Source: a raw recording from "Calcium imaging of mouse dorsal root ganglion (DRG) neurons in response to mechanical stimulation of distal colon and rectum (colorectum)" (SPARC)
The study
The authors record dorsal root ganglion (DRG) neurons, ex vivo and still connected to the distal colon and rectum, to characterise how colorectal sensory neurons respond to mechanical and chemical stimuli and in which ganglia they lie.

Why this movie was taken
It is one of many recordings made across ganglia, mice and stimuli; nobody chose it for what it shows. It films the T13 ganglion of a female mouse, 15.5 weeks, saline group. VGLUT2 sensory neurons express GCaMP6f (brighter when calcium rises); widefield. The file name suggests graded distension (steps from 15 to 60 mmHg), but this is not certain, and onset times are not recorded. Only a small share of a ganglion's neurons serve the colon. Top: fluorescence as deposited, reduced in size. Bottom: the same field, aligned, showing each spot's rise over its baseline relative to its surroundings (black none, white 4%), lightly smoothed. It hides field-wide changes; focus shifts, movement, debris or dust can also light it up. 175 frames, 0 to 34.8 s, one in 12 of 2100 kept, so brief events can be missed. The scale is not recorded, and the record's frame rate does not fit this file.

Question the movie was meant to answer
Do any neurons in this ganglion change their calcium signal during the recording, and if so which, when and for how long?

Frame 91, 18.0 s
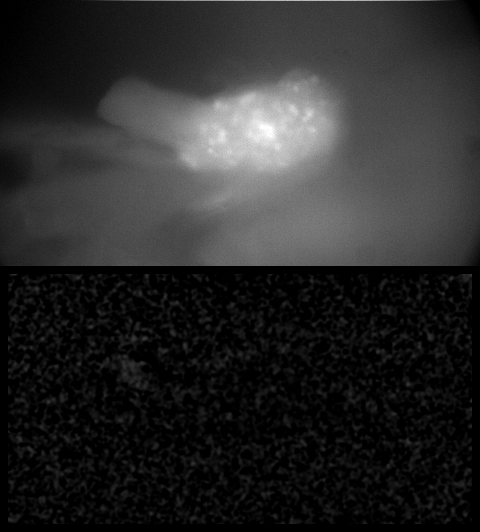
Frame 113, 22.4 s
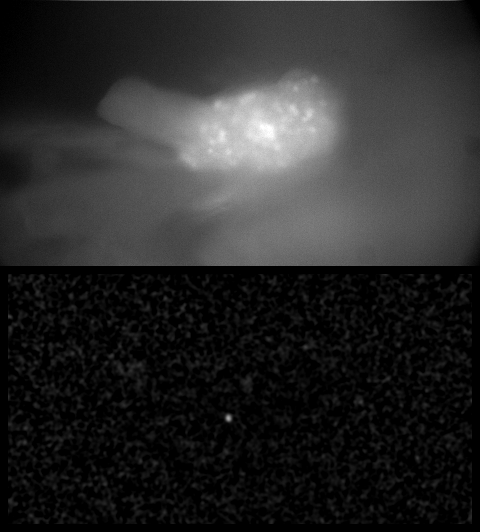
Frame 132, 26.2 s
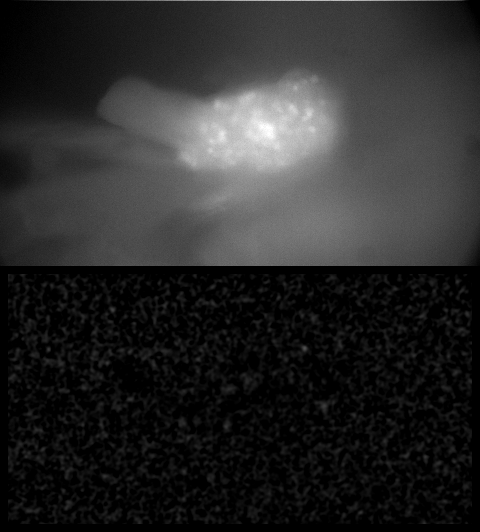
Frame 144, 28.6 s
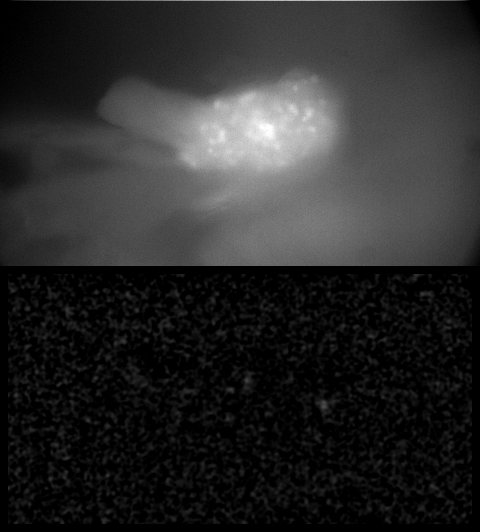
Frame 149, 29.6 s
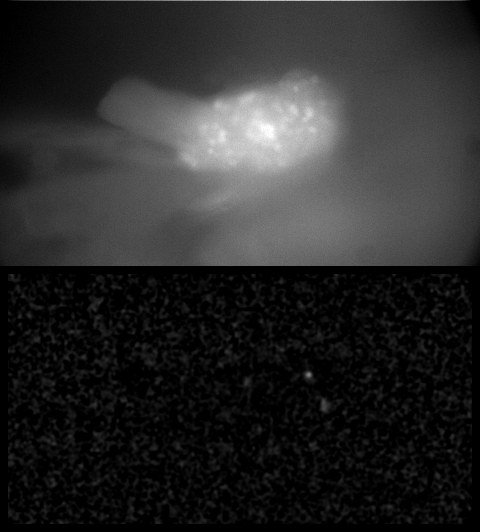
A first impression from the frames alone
A neuron silent in the two smaller pulls fires soon after each of the two largest and stops on each release. Seen: the soma shows no clear rise during the pulls near 4.8 and 11.2 s. It rises about 0.4-0.6 s after the larger pulls near 17.7 and 24.2 s. It is back at rest by 24.0 s after the third release and stays silent after the fourth. The latency is similar in both steps, and the rises and falls occur while the tissue is held still. Known: high-threshold colorectal afferents need strong distension. Inference: this is a high-threshold stretch afferent in T13. Against it: the cell was already fading from activity at 0.0 s, there are only two effective steps, and the notes report no clear response in two other distension recordings at other depths.

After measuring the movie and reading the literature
Sensory neuron fires only during strongest gut stretches
In one recording of one mouse ganglion, a single nerve cell gave five brief calcium flashes after the first second, all five during the two largest of four probable gut-stretch steps, which fits a known type of strong-stretch sensor but was not seen again.

One T13 sensory neuron, in one recording, gave five calcium transients after the first second, and all five fell within the two largest of four tissue displacements. What cannot be tested here comes first: pressure was not logged, the cell carries no colon label, and no other movie repeats distension at this focus.

The displacement trace shows four holds of about 5 s, matching the authors' published 15, 30, 45 and 60 mmHg series. That these are those pressures is inferred.

The cell is real. Its transients are compact spots on one soma, 1.5-4.0% above the surroundings against noise of 0.29%, and a shift of the size seen accounts for at most 0.17%. All five peaks survive without ring or registration, so the processing did not make them. Hold means are 0.13, 0.12, 1.54 and 0.98%. Added events of 1.5% or more would have been found in the first two holds; events of 1% would be missed about half the time.

The first reader's wording needs correction. The neuron does not fire through the hold and stop on release. It returns to baseline mid-hold (19.4 s; 25.6-27.0 s), and its last transient in hold 4 is over before release. The 0.4-0.6 s latency holds, though in step 3 that first event is the weakest.

The best explanation is an ordinary high-threshold distension afferent (about 60%). In favour, the cell is silent for 35 s of mucosal shear at the same focus, and the timing match has p = 0.023 across nine active cells, the only one of 11 cell-recordings with four or more events to fit the window at any shift. Against it, the cell was already decaying from activity at 0.0 s, so the count is five of six including the start; the two holds were singled out after the fact; only two steps were effective; and 0 of 2 other distension recordings show it, though both are focused elsewhere. Other cells fire in clusters unrelated to steps. Chance clustering of ongoing firing keeps about 30%. Pressure only ascends, so threshold and recruitment by repetition cannot be separated.

The nearest paper, the source itself, already reports high-threshold afferents in thoracolumbar ganglia and T13's prominence. The authors elsewhere note that colorectal afferents near threshold fire only a few spikes, and splanchnic afferents needing more than 40 mmHg are described. Nothing new is left beyond one more probable example of a known class.

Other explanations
1. Ongoing firing that clustered in the second half by chance: about 30%. For: active at 0.0 s; other cells fire in clusters unrelated to steps, e.g. (240,102) at 0.4, 4.2, 31.2 s and (277,103) throughout; (309,108) rises at 29.6 s as step 4 releases; the cell was quiet in both other distension movies; counting the start, five of six events in 29% of the time has a uniform chance of 0.0096 (0.0021 for five of five), assuming independent events and ignoring window choice. Against: family-wise p 0.023 and 1 of 11 base rate; silence in same-focus shear.
2. Recruitment by repetition or history rather than threshold: about 7%. Pressure and order are completely confounded; nothing here separates them.
3. Non-colonic afferent excited by traction on nerve or ganglion: about 2%. Displacement and pressure covary; no label.
4. Movement, focus or dust artefact: about 1%. Shift test, spot shape and return to baseline in a still hold speak against it.

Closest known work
PMC7991386 (opened), nearest: same preparation, indicator, ganglion level, protocol and class. Differs: its HT cells respond from 30 mmHg; here the probable 30 mmHg hold is silent.
PMC6513768 (opened): same lab and protocol in L5-S1; 791 afferents, 18.2% of L6 HT muscular; says colorectal afferents at threshold give only a few spikes in a seconds-long stimulus, matching the sparse firing. Differs: lumbosacral.
PMC6288476 (opened, review): splanchnic somata in T10-L1; serosal/mesenteric high-threshold afferents respond above 40 mmHg, which fits a 45 mmHg threshold. Differs: mostly nerve recordings.
PMC6971316, PMC4220011 (opening of abstract only): splanchnic or colonic afferents and noxious mechanical stimuli.
Left as new: nothing beyond one more probable example.

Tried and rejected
Motion artefact. Ring or registration creating the events: rejected, the peaks survive without either. Blurred response in lyr2/lyr1: disks of r 6 and 9 px give at most 0.30% in any hold, the largest being lyr2 hold 4 (0.30 against 0.09-0.18%), too small to call; sharpness near the soma is 107-115 there against 43 in lyr3, so focus differs. The injection test in lyr2 assumes an in-focus event, so it does not make that negative strong. The automatic ROI list mixed edge noise with cells and its output was cut; its per-ROI p values are not used. My earlier view that the timing test fails after correction for several cells was wrong: the corrected p is 0.023. L2 analyses: wrong panel layout, edge-noise ROIs, and no clean graded responder in the rise panel, so there is no positive control for graded distension responses. Full 2100-frame rate not available.

